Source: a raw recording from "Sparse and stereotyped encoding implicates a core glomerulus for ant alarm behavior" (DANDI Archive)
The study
The authors image odour-evoked calcium in the antennal lobe, the brain's first smell centre, of living clonal raider ants (Ooceraea biroi). They ask how alarm pheromones are represented across glomeruli and how alike this is between individuals. The collection covers alarm pheromones, general odorants and paraffin oil as negative control.

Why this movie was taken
It is one trial of the unilateral alarm pheromone set, from one worker (98-104 days into adulthood; ObirOrco-QF2, 15xQUAS-GCaMP6s, ie1-DsRed). 12% 4-methyl-3-heptanol was given from 2.3 to 7.3 s. GCaMP6s in olfactory sensory neuron axons brightens as calcium rises. Right antennal lobe; up is lateral, right anterior, though the picture may be rotated or mirrored. Two-photon maximum projection of 8 of 33 planes (35-140 µm deep, 15 µm apart), so depth is lost. 40 volumes, about 1.2 s apart, 0 to 47.18 s; 0.385 µm per pixel. Left: fluorescence, dim planes brightened, fixed contrast. Right: largest dF/F among planes against the first two volumes, black 0% or less, white +150%; falls are not shown. Sideways movement was corrected; tissue movement or depth drift can still cause speckle, patches or bright edges. Not chosen for what it shows; it may be uneventful.

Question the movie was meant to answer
Does fluorescence in the antennal lobe change around the odour stimulus, and if so where, when and for how long?

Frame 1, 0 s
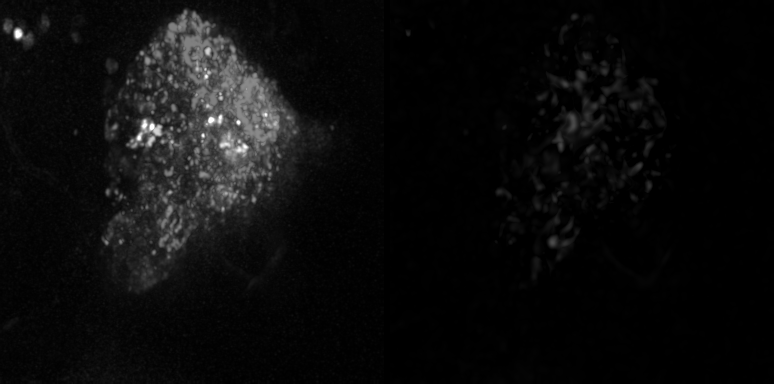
The axon terminals of the ant's olfactory sensory neurons are at rest here, about two seconds before the odour arrives. These neurons sit in the antenna, and those carrying Orco, the co-receptor for odorant receptors, drive GCaMP6s in this line. Their axons run to the antennal lobe and end in glomeruli, where they synapse onto projection neurons and local interneurons. In insects generally, neurons with the same receptor converge on the same glomerulus, and clonal raider ants have about 500 of them. When an odorant opens the receptor channels, spikes reach the terminals, calcium enters and GCaMP6s brightens. The test is whether 4-methyl-3-heptanol, an alarm pheromone of this species, recruits few glomeruli or many.

The lobe is already visible as a densely packed, granular neuropil with several intense clusters. This resting fluorescence reflects indicator amount and axon density as well as calcium, so the brightest clusters need not be the most active. The dF/F is low and scattered in small slivers across the lobe, with no glomerulus-sized focus standing out. Because this volume is part of its own baseline, those slivers most likely reflect slight tissue movement or noise, though small spontaneous calcium fluctuations cannot be excluded.

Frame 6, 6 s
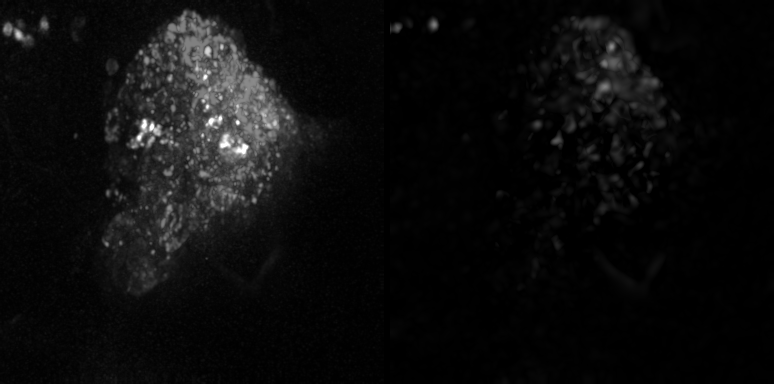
A small group of sensory axon terminals probably takes up calcium while 4-methyl-3-heptanol is on. Two or three compact foci rise in the lateral part of the lobe (if the stated orientation holds), from near baseline at 2 s to about 30% at 4 s. The innermost of them, about 5 µm across and farthest from the lateral end, reaches about 60% by 5 s and stays there at 6 s. Those nearer the lateral end climb to about 55% by 6 s, with a weaker haze around them. The foci keep their places across volumes, and the lobe's raw texture at 4 to 6 s still closely matches that at 2 s, so a large depth shift is unlikely to have made them. Most of the lobe shows only speckle. That suggests sparse recruitment so far, as found for this pheromone in other clonal raider ants (PMC11265976), though slight drift could contribute.

The short delay after odour onset could combine delivery time, the slow rise of GCaMP6s and the 1.2 s sampling. A ring in the anteromedial lobe at 5 s is gone by 6 s, and a granular ring sharpens there in the raw fluorescence, so it probably slipped briefly into the imaged planes. The bright spots outside the lobe already differ from baseline at 2 s and flicker from volume to volume, so small movements are present too.

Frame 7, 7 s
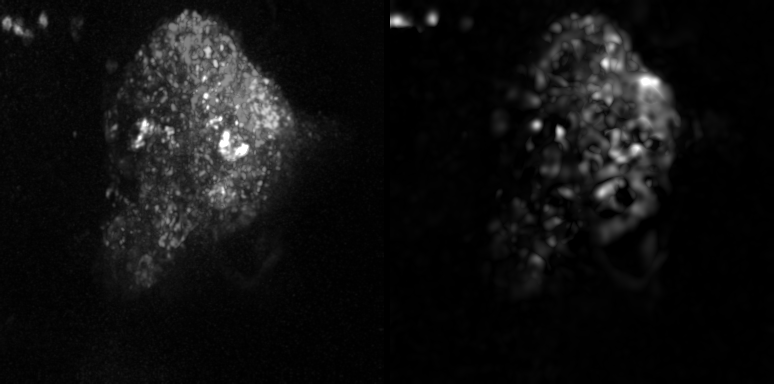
The brain itself has probably shifted within the head, most likely in depth, so this volume cannot be read simply as odour-evoked calcium spreading through the lobe. The dF/F jumps almost everywhere in one 1.2 s step, and much of it forms rims, a ring around a dark core and slivers, rather than filled glomeruli. The resting fluorescence supports this: the two intense terminal clusters change shape, the surrounding grains rearrange, and bright spots outside the lobe also strengthen. The ant may have moved its muscles or gut; an alarm reaction is possible, but one trial cannot show that.

The sensory terminals may still be responding beneath this. The innermost of the lateral foci stays near the 60% it had at 5 and 6 s, although its outline breaks up, while its lateral neighbour more than doubles to about 117%. Terminals already loaded with calcium would explain the steady one; the jump in its neighbour fits the shift. A new intense patch with a smoother haze also appears at the anterolateral margin. It could be a strongly recruited glomerulus late in the odour pulse, or brighter neuropil carried into the imaged planes. Persistence at fixed sites once the tissue settles would favour calcium.

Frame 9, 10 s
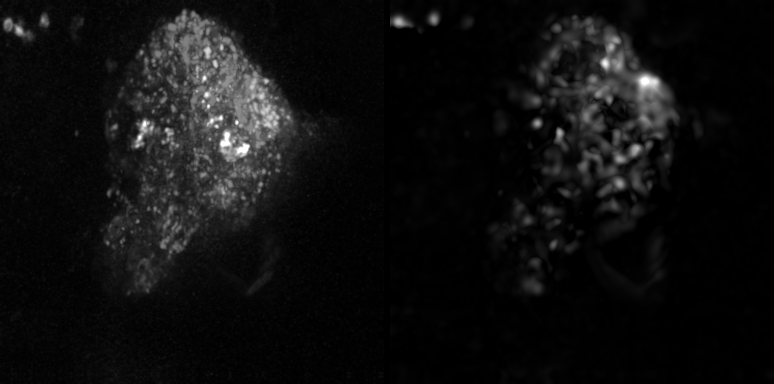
The brain probably stays displaced after the odour ends at 7.3 s, then shifts again, so most of the calcium signal in the sensory terminals is still mixed with movement. At 8 s the ring in the medial part of the lobe persists and a mid-lobe patch briefly brightens. By 10 s both have weakened, the ring most, and the granular cluster beside it has lost its brightness too. Faint tissue beyond the lobe changes shape over the same volumes, which favours brain movement over glomeruli switching off together.

The anterolateral focus and its smooth haze stay in place through all three volumes at a nearly constant level. That fits sensory terminals whose calcium outlasts the pulse, prolonged by lingering odour or slow GCaMP6s decay. However, the focus lies on the dim lobe margin with no equally prominent cluster in the raw fluorescence, and the granules beneath its haze brightened only when the lobe shifted, so a sustained displacement could also produce both.

The innermost lateral focus is the better case. It still reads near 60% at 10 s, the level it reached during the pulse and before the shift, so calcium lingering in those terminals is the simplest reading, though displacement blurs its outline.

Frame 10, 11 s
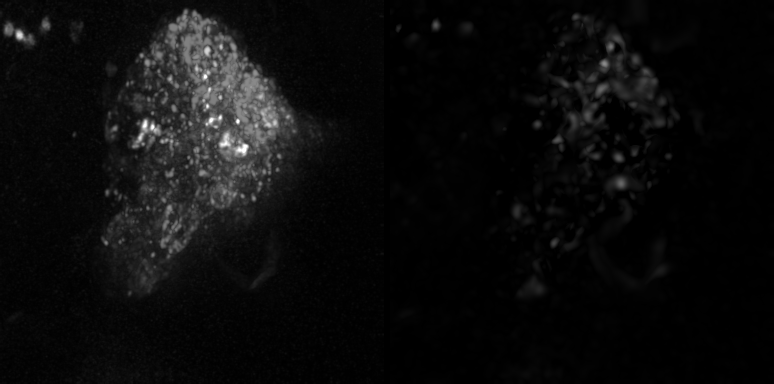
The brain has probably moved back toward its starting depth, and most of the apparent activity goes with it. In one volume, about 4 s after the odour ended, dF/F drops across the lobe, and the bright spots outside it, which cannot be olfactory terminals in glomeruli, fade too. The raw grains rearrange again, so the tissue has not fully settled.

The anterolateral focus held nearly steady for three volumes, then collapsed to a weak haze. Terminal calcium read through GCaMP6s would usually fade more gradually, so the lingering-calcium reading of that focus now looks less likely than displaced tissue, although the residual haze could include some decaying response.

The innermost lateral focus survives the return at about 45%, close to its level during the pulse and within about 2 µm of its place. That makes it the best candidate for odour-evoked calcium still held in the terminals. Its lateral neighbour halves, back to the level it had at 6 s, so its doubling at 7 s was probably movement. A focus in the medial half loses about a third; it emerged only with the 7 s shift, so its link to the odour is uncertain.

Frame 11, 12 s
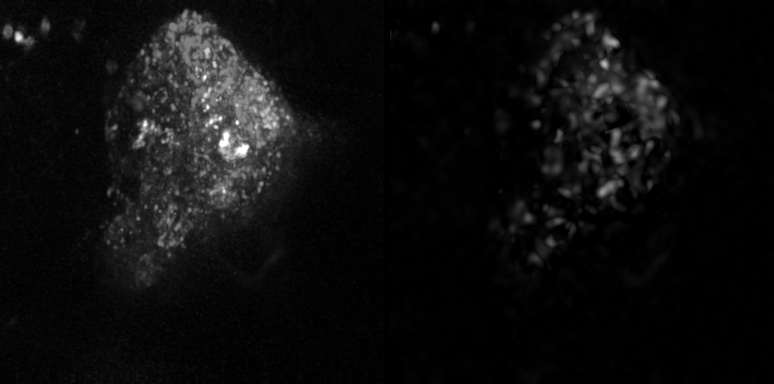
The brain probably moves again instead of settling, about 5 s after the odour ended, so the renewed dF/F across the lobe is unlikely to be a second wave of sensory input. It returns in one volume mostly as short, elongated slivers. In the raw fluorescence the anterior terminal cluster becomes more compact and intense, the posterior one shrinks, and the medial tip fades. Faint tissue beyond the lobe also changes shape. Opposite changes in neighbouring structures fit a new depth or tilt better than shared calcium entry.

The medial focus I listed at 11 s now looks weaker as a candidate glomerulus, because an elongated patch displaced from it has taken its place. Among the lateral foci, the innermost is back near 60%, the level it reached during the pulse, so its terminals probably remain loaded with calcium and the dip at 11 s reflects position. Its lateral neighbour brightens further, but a rise this late after the odour is not simple decay. The anterolateral haze also strengthens after its collapse, again more like tissue moving through the imaged planes.

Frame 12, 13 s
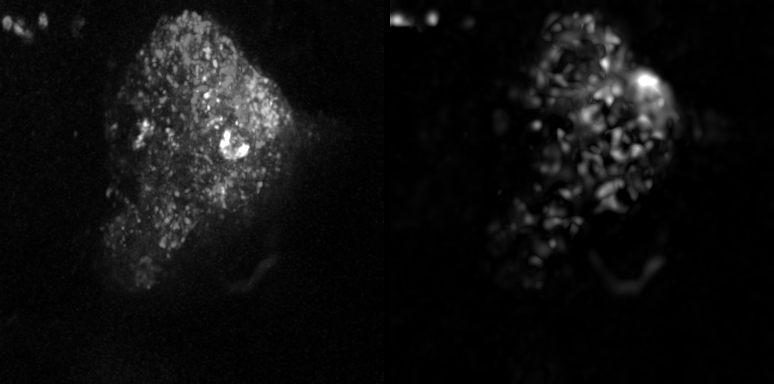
The brain probably shifts further toward the displaced position it held from 7 to 10 s, and the anterolateral focus returns with it. About 6 s after the odour ended, that focus goes in one volume from weak haze to the +150% ceiling. The bright spots outside the lobe strengthen in the same step, as they did when the focus first appeared, and both faded at 11 s. A curved strand beyond the medial side, possibly trachea or other non-neural tissue, also thickens in the raw fluorescence. This repeated pairing strongly favours brighter neuropil or surface tissue moving into the imaged planes over renewed calcium entry, though a delayed response in those terminals cannot be excluded.

Within the lobe, the anterior terminal cluster opens into a ring around a darker core, while several mid-lobe slivers keep their shapes from 12 s. Persistence there may therefore reflect a held displacement, not sustained glomerular activity. A small round spot beside the anterolateral focus climbs to about 90%, after a smaller rise at 12 s. This could be slow calcium build-up in a few terminals, but it coincides with the shift. The innermost lateral focus stays near 60%.

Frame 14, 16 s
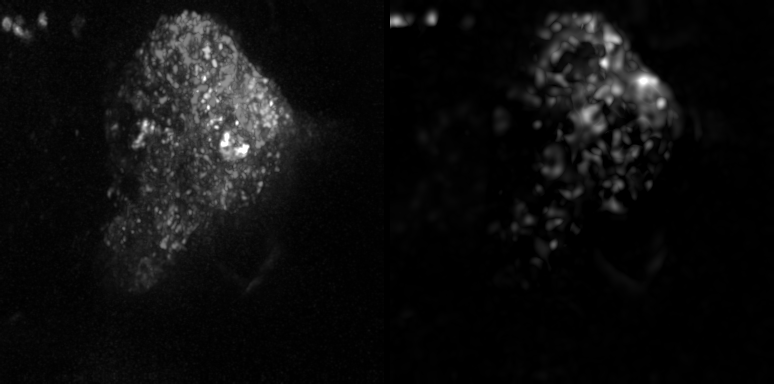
The brain probably stays near its displaced position but keeps drifting or tilting slightly, so these volumes show no clear new sensory input 7 to 9 s after the odour ended. The lateral half of the lobe largely keeps its pattern, while slivers in the anteromedial part rearrange. One patch there brightens at 15 s, then breaks into smaller, weaker fragments by 16 s. The curved strand beyond the medial side thins and fades over the same interval, so movement again explains this better than glomeruli switching off.

The anterolateral focus loses only about a tenth at 15 s and then holds, so it shows no real decay. The small round spot beside it stays near 95%, neither fading nor following the anteromedial patch, so slow calcium in a few terminals remains possible there. The innermost lateral focus also holds near 60%, 8 s after the pulse. The notched mid-lobe patch and nearby ring persist, possibly as terminals still holding calcium, though a held displacement would preserve them too.

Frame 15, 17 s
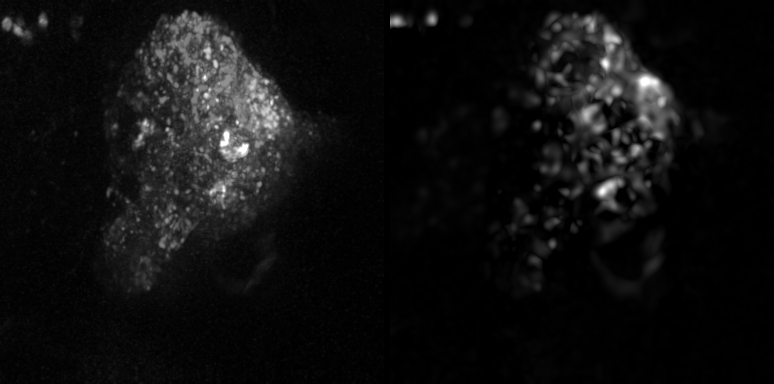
The brain probably tilts or deforms again, mainly along its anteromedial side, about 10 s after the odour ended. In one volume an intense, lobed patch appears there, and the raw fluorescence shows a granular terminal cluster at the same place that was barely visible at 16 s. Real calcium entry could light such a cluster, but neighbouring tissue changes in the same step: the anterior terminal cluster opens from a near ring into a crescent with a separate piece, and the faint strand beyond the medial edge returns as a fuller loop. Sensory terminals could not drive that strand, so a cluster carried into the imaged planes is likelier than late recruitment of a glomerulus.

The posterior mid-lobe patch, the ring near it and the bright spots outside the lobe barely change, so the shift is not uniform. The anterolateral focus and haze strengthen slightly instead of decaying. The innermost lateral focus stays at its earlier level.

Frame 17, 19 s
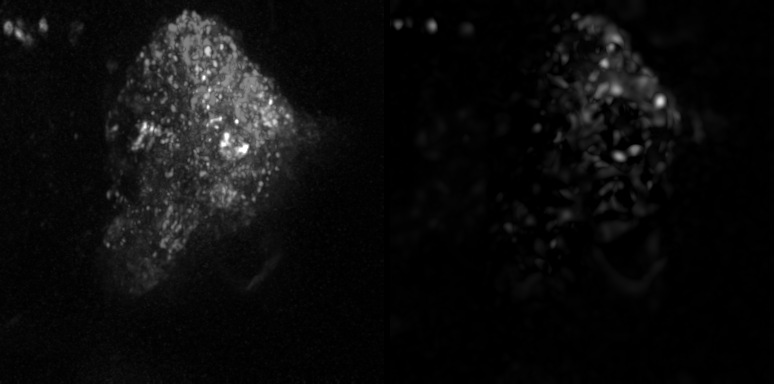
The brain probably returns toward its starting depth for a second time, about 12 s after the odour ended, and most of the apparent activity disappears with it. The pattern barely changes up to 18 s, apart from a brighter anterolateral focus and a dimmer anteromedial patch. Then, in one volume, the focus collapses to weak haze, the patch breaks into slivers, and the bright spots outside the lobe fade. The posterior terminal cluster enlarges and brightens in the same step. This repeats the coupled loss at 11 s, so that focus tracks brain position far better than GCaMP6s decay.

The innermost lateral focus does not follow. It stays near 57%, close to the level it reached during the pulse, whether the lobe is displaced or back, so its terminals probably still hold calcium 12 s after the odour, through lingering odour or slow clearance. A small round spot beside the lost focus also stays bright, near 110%, matching a discrete grain in the raw fluorescence. It has risen gradually since 12 s and ignores this shift; slow calcium or slow drift of one grain could explain it. Two neighbouring oval foci now stand out within the intense anterior cluster, where a slight misalignment could create them.

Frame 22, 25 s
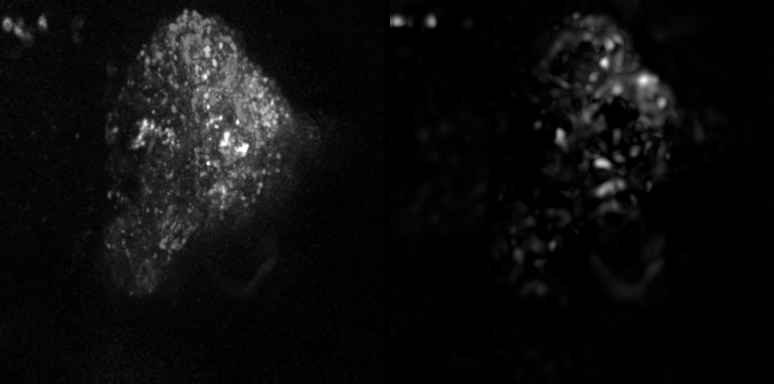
The brain probably rocks between two positions here, and the sensory terminals show no clear new odour-linked response 14 to 18 s after the odour ended. By 22 s the lobe is close to its starting position, with most slivers and the curved medial strand gone from dF/F. The anterolateral focus and mid-lobe patches then return at 23 s, fade at 24 s and return at 25 s in nearly the same pattern, with the bright spots outside the lobe following. Terminals read through GCaMP6s would be unlikely to switch this many sites off and on together in single 1.2 s steps. Rhythmic muscle, gut or pumping movement could do it, though sampling this slow may disguise a faster rhythm. The medial strand stays visible at 24 s, so the tissue does not return as a rigid block.

The candidate odour response probably begins to fade. The innermost lateral focus, near 60% up to 22 s, reads about 40% from 23 to 25 s in both positions, which fits calcium slowly clearing from those terminals. The small round anterolateral spot has also passed its peak, from about 110% to 80%, while a weak lateral haze persists around both. Slow drift and bleaching could contribute, because a compact mid-lobe focus grows over the same volumes, too late to follow the pulse.

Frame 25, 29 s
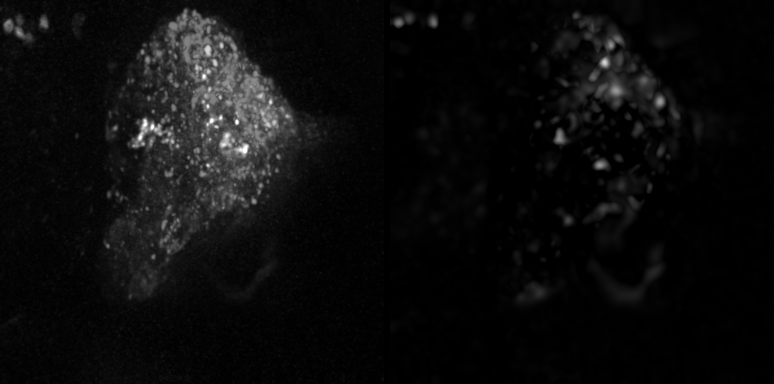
The brain probably holds its displaced position until about 28 s, then moves back partway, so the sensory terminals show no clear new response 18 to 22 s after the odour. The anterolateral focus dims slightly at 27 s, returns at 28 s, then collapses to weak haze at 29 s. The mid-lobe slivers thin out with it, while the granular anteromedial cluster loses raw fluorescence and a patch appears at the medial tip. Opposite changes along the lobe favour tilt or deformation over terminals losing calcium together. The spots outside the lobe weaken one volume before the focus does, and the medial strand remains, so these tissues are not moving as one block. A hold of several seconds also makes steady rhythmic pumping less likely than irregular shifts.

The small anterolateral spot, a soft focus near it and two mid-lobe patches survive the collapse. They could be glomeruli with residual calcium, but incomplete return to the starting position would also preserve them.

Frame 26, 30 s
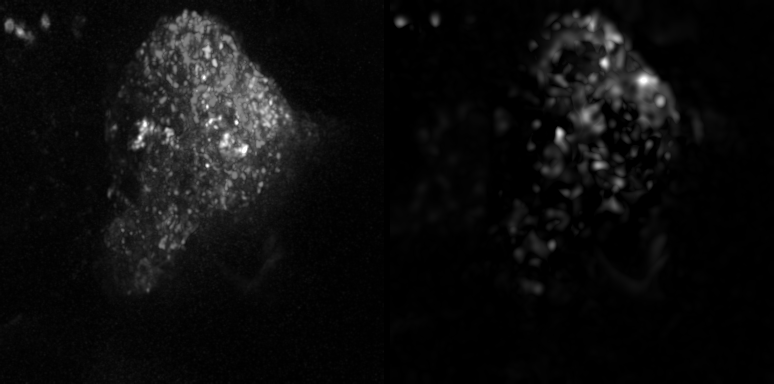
The brain probably moves again, into a different tilt rather than simply back to its earlier displaced position, so the lobe-wide rise about 23 s after the odour ended is unlikely to be new sensory input. In one volume the anterolateral focus returns to near the +150% ceiling and slivers fill the mid-lobe. Meanwhile the curved medial strand fades, while the patch at the medial tip stays about as bright. In the raw fluorescence the posterior terminal cluster splits into a compact piece and a fainter one, which fits a new slice through the same axon terminals.

The bright spots outside the lobe do not strengthen this time, so their coupling to the focus is looser than I suggested at 13 and 19 s. That leaves some room for local calcium entry, though uneven deformation still fits better. The small round anterolateral spot keeps its place, while the soft focus near it dims and a lobed mid-lobe patch brightens. Neither change resembles decay from the pulse.

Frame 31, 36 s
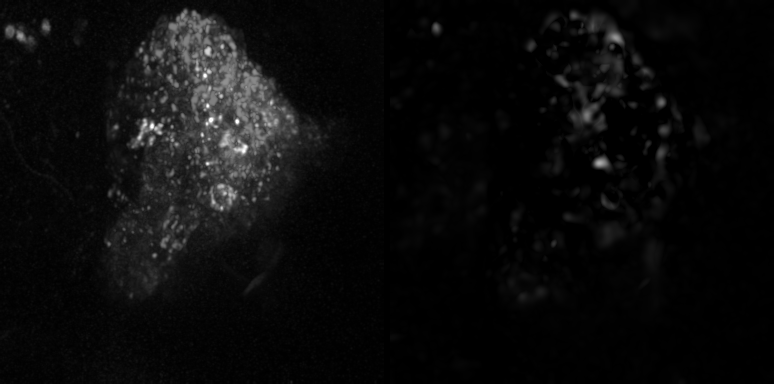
The brain probably rocks twice more and then moves back toward its starting depth, so the sensory terminals show no clear new response 24 to 29 s after the odour ended. The anterolateral focus collapses at 33 s, returns at 34 s, dims at 35 s and is gone at 36 s, when most mid-lobe slivers and the medial strand's dF/F loop go too. A thin thread behind the lobe, perhaps trachea, which was visible at 0 to 1 s, reappears in the raw fluorescence at 36 s, which fits a return toward the starting planes. The bright spots outside the lobe lose nearly all of their dF/F at 35 s, one volume before the focus does.

The anteromedial terminals are now a clear granular ring in the raw fluorescence yet give only a thin crescent of dF/F. Their brightness is therefore near baseline, which supports my 17 s reading that this cluster moves in and out of the planes.

The innermost lateral focus is down to about 30%, half its level during the pulse, consistent with slow clearance of calcium, though bleaching and drift could add to the fall. One compact mid-lobe focus stays put and strengthens slightly as its surroundings fade. It could be a glomerulus with spontaneous calcium or a local misalignment, but so late a rise is not decay from the pulse.

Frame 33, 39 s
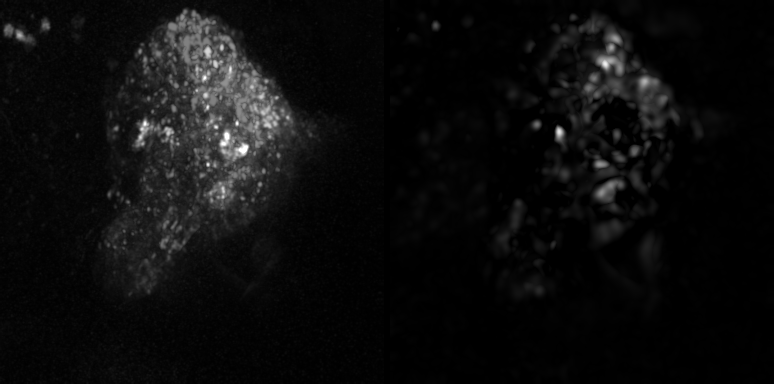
The brain probably moves out of its near-starting position into another tilt, so the sensory terminals show no clear new response about 30 to 32 s after the odour ended. The change is uneven. At 38 s, foci strengthen toward the lateral end and one appears beside the posterior terminal cluster; at 39 s, dF/F spreads along the anterolateral margin and through the medial half. In the raw fluorescence, the anteromedial ring fills into a granular cluster and gains a lobed dF/F patch, while the posterior cluster splits in two. The thread behind the lobe fades meanwhile, which fits a new slice through the tissue. The bright spots outside the lobe stay dim as the anterolateral margin brightens, so this tilt differs from the earlier ones, where both rose together.

The lateral and anterolateral rise builds over two volumes, so spontaneous calcium entry there cannot be excluded, but it has no link in time to the pulse. The compact mid-lobe focus I noted at 36 s persists, but dims and narrows by 39 s as its surroundings rearrange, leaving it ambiguous.

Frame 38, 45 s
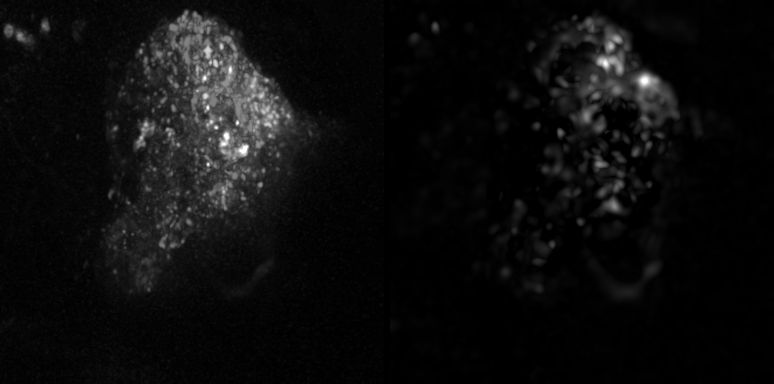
The brain probably rocks on through several positions, so the sensory terminals still show no clear odour-linked response 33 to 38 s after the pulse. The anterolateral haze almost vanishes at 40 s, then returns at 41 s as an intense focus and stays, dimming only at 42 s. That one-volume loss weakens the spontaneous-calcium option I left open there at 39 s, because GCaMP6s would rarely clear and refill so abruptly.

The anteromedial terminals show the movement best. Their lobed patch fragments by 41 s, re-forms at 44 s and breaks up again at 45 s, while the curved medial strand does the reverse, fullest when the patch is in pieces. Non-neural tissue trading places with terminals fits alternating tilts.

The foci toward the lateral end dim at 40 s but keep their places throughout, and the one beside the posterior cluster weakens after 40 s. Local calcium remains possible at both, but neither follows the odour's timing.

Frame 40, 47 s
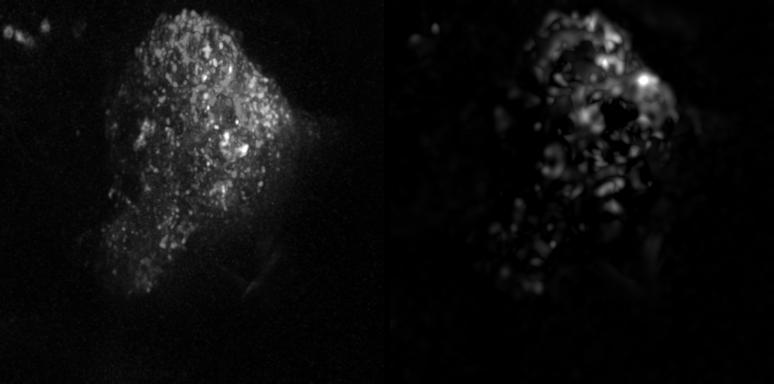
The brain probably holds its displaced position at 46 s, then tilts again by 47 s, so the trial ends without a clear return to baseline. At 47 s the curved medial strand almost vanishes from dF/F, a thin thread replaces it in the raw fluorescence, and arcs strengthen near the lateral end. Non-neural tissue changing with the lobe again favours movement. The anterolateral focus stays near the ceiling about 40 s after the pulse, far too long for simple GCaMP6s decay.

Two soft, rounded foci brighten just posterior to it at 46 s and dim again by 47 s, while the strand still holds its shape at 46 s. Brief spontaneous calcium entry into terminals is possible, but one volume cannot settle it.

Overall, the lateral foci that rose at 4 to 6 s remain the best candidates for an odour response. Movement from 7 s hides how long those nearer the lateral end last, but the innermost can be followed: it stayed near 60% from 5 to 22 s through several shifts and has since fallen to about 35 to 45%. That outlines a sustained, slowly fading signal in a few terminals, although drift and bleaching blur the decline and movement hides how many other glomeruli took part.

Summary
Olfactory sensory neurons carry odour signals from the antenna to glomeruli in the antennal lobe, where spikes let calcium into their axon terminals and GCaMP6s brightens. At 0 s the terminals are at rest, with no glomerulus-sized focus in dF/F. During the 4-methyl-3-heptanol pulse, two or three compact foci in the lateral part of the lobe rise from near baseline at 2 s to about 30% at 4 s and 55 to 60% by 6 s, probably the start of sparse calcium entry.

At 7 s the brain probably shifts in depth, and dF/F jumps almost everywhere. From then on it appears to rock irregularly between positions. Much of the apparent activity collapses at 11, 19, 22, 24, 29, 33, 36 and 40 s and returns in between, often in single 1.2 s steps. The anterolateral focus is weak at 11 s but intense at 17, 30 and 47 s. Raw terminal clusters and non-neural tissue change alongside it, which favours movement over repeated sensory input. The innermost lateral focus behaves differently: it stays near 60% from 5 to 22 s whether the lobe is displaced or not, then falls to roughly 30 to 45%.

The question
Probably yes, in a few terminals. The lateral foci rise during the pulse, before the large movement, while the raw tissue texture still matches that at 2 s. The innermost one, about 5 µm across, gives a readable time course: onset between 2 and 5 s, a plateau for about 15 s after the odour ended, then a slow, partial decline that bleaching and drift blur. The foci nearer the lateral end mix with movement from 7 s, so their duration is unknown. In another trial of this odour in the same ant, a focus of similar size at the anterior margin rose at 4 to 6 s, lasted past 15 s and decayed over about 20 s, so a long-lasting signal is not evidence against calcium. No comparable focus appeared at the matching lateral place in that trial, so this site is not confirmed. Sparse responses are reported for this pheromone in other clonal raider ants (PMC11265976).

The stronger, wider rise from 7 s is not reliable evidence of odour-evoked calcium: it falls at 11 s, recurs at 17 and 30 s, and remains at 47 s, some 40 s after the pulse. A broad response hidden within it cannot be excluded.

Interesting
1. The first large shift comes at 7 s, about 5 s after odour onset. It could be a motor reaction to alarm pheromone. A 4-methyl-3-heptanone trial of this ant also shows a shift near 7 s, but a repeat of the present odour does not shift until about 12 s, and it also moves later, so coincidence is quite possible (low confidence). Compare movement onset in pheromone, general-odour and paraffin oil trials while filming the antennae, legs and abdomen.

2. A small round anterolateral spot climbs gradually from about 12 s, peaks near 110% at 18 to 21 s and fades over the next 20 s, ignoring most of the lobe's shifts. It could be terminals with delayed, slow calcium or one bright grain drifting in depth (undecided). Finding the same late time course at the same site in repeats, but not with paraffin oil, would favour calcium.

3. The lobe revisits similar configurations, as at 17, 30 and 47 s, while the curved medial strand changes separately. Muscle, gut or pumping could deform the brain against tracheae or other tissue. I am fairly sure of movement, but not of its source or the strand's identity. Faster volumes with a calcium-insensitive structural marker, alongside gut and muscle recording, would test this.

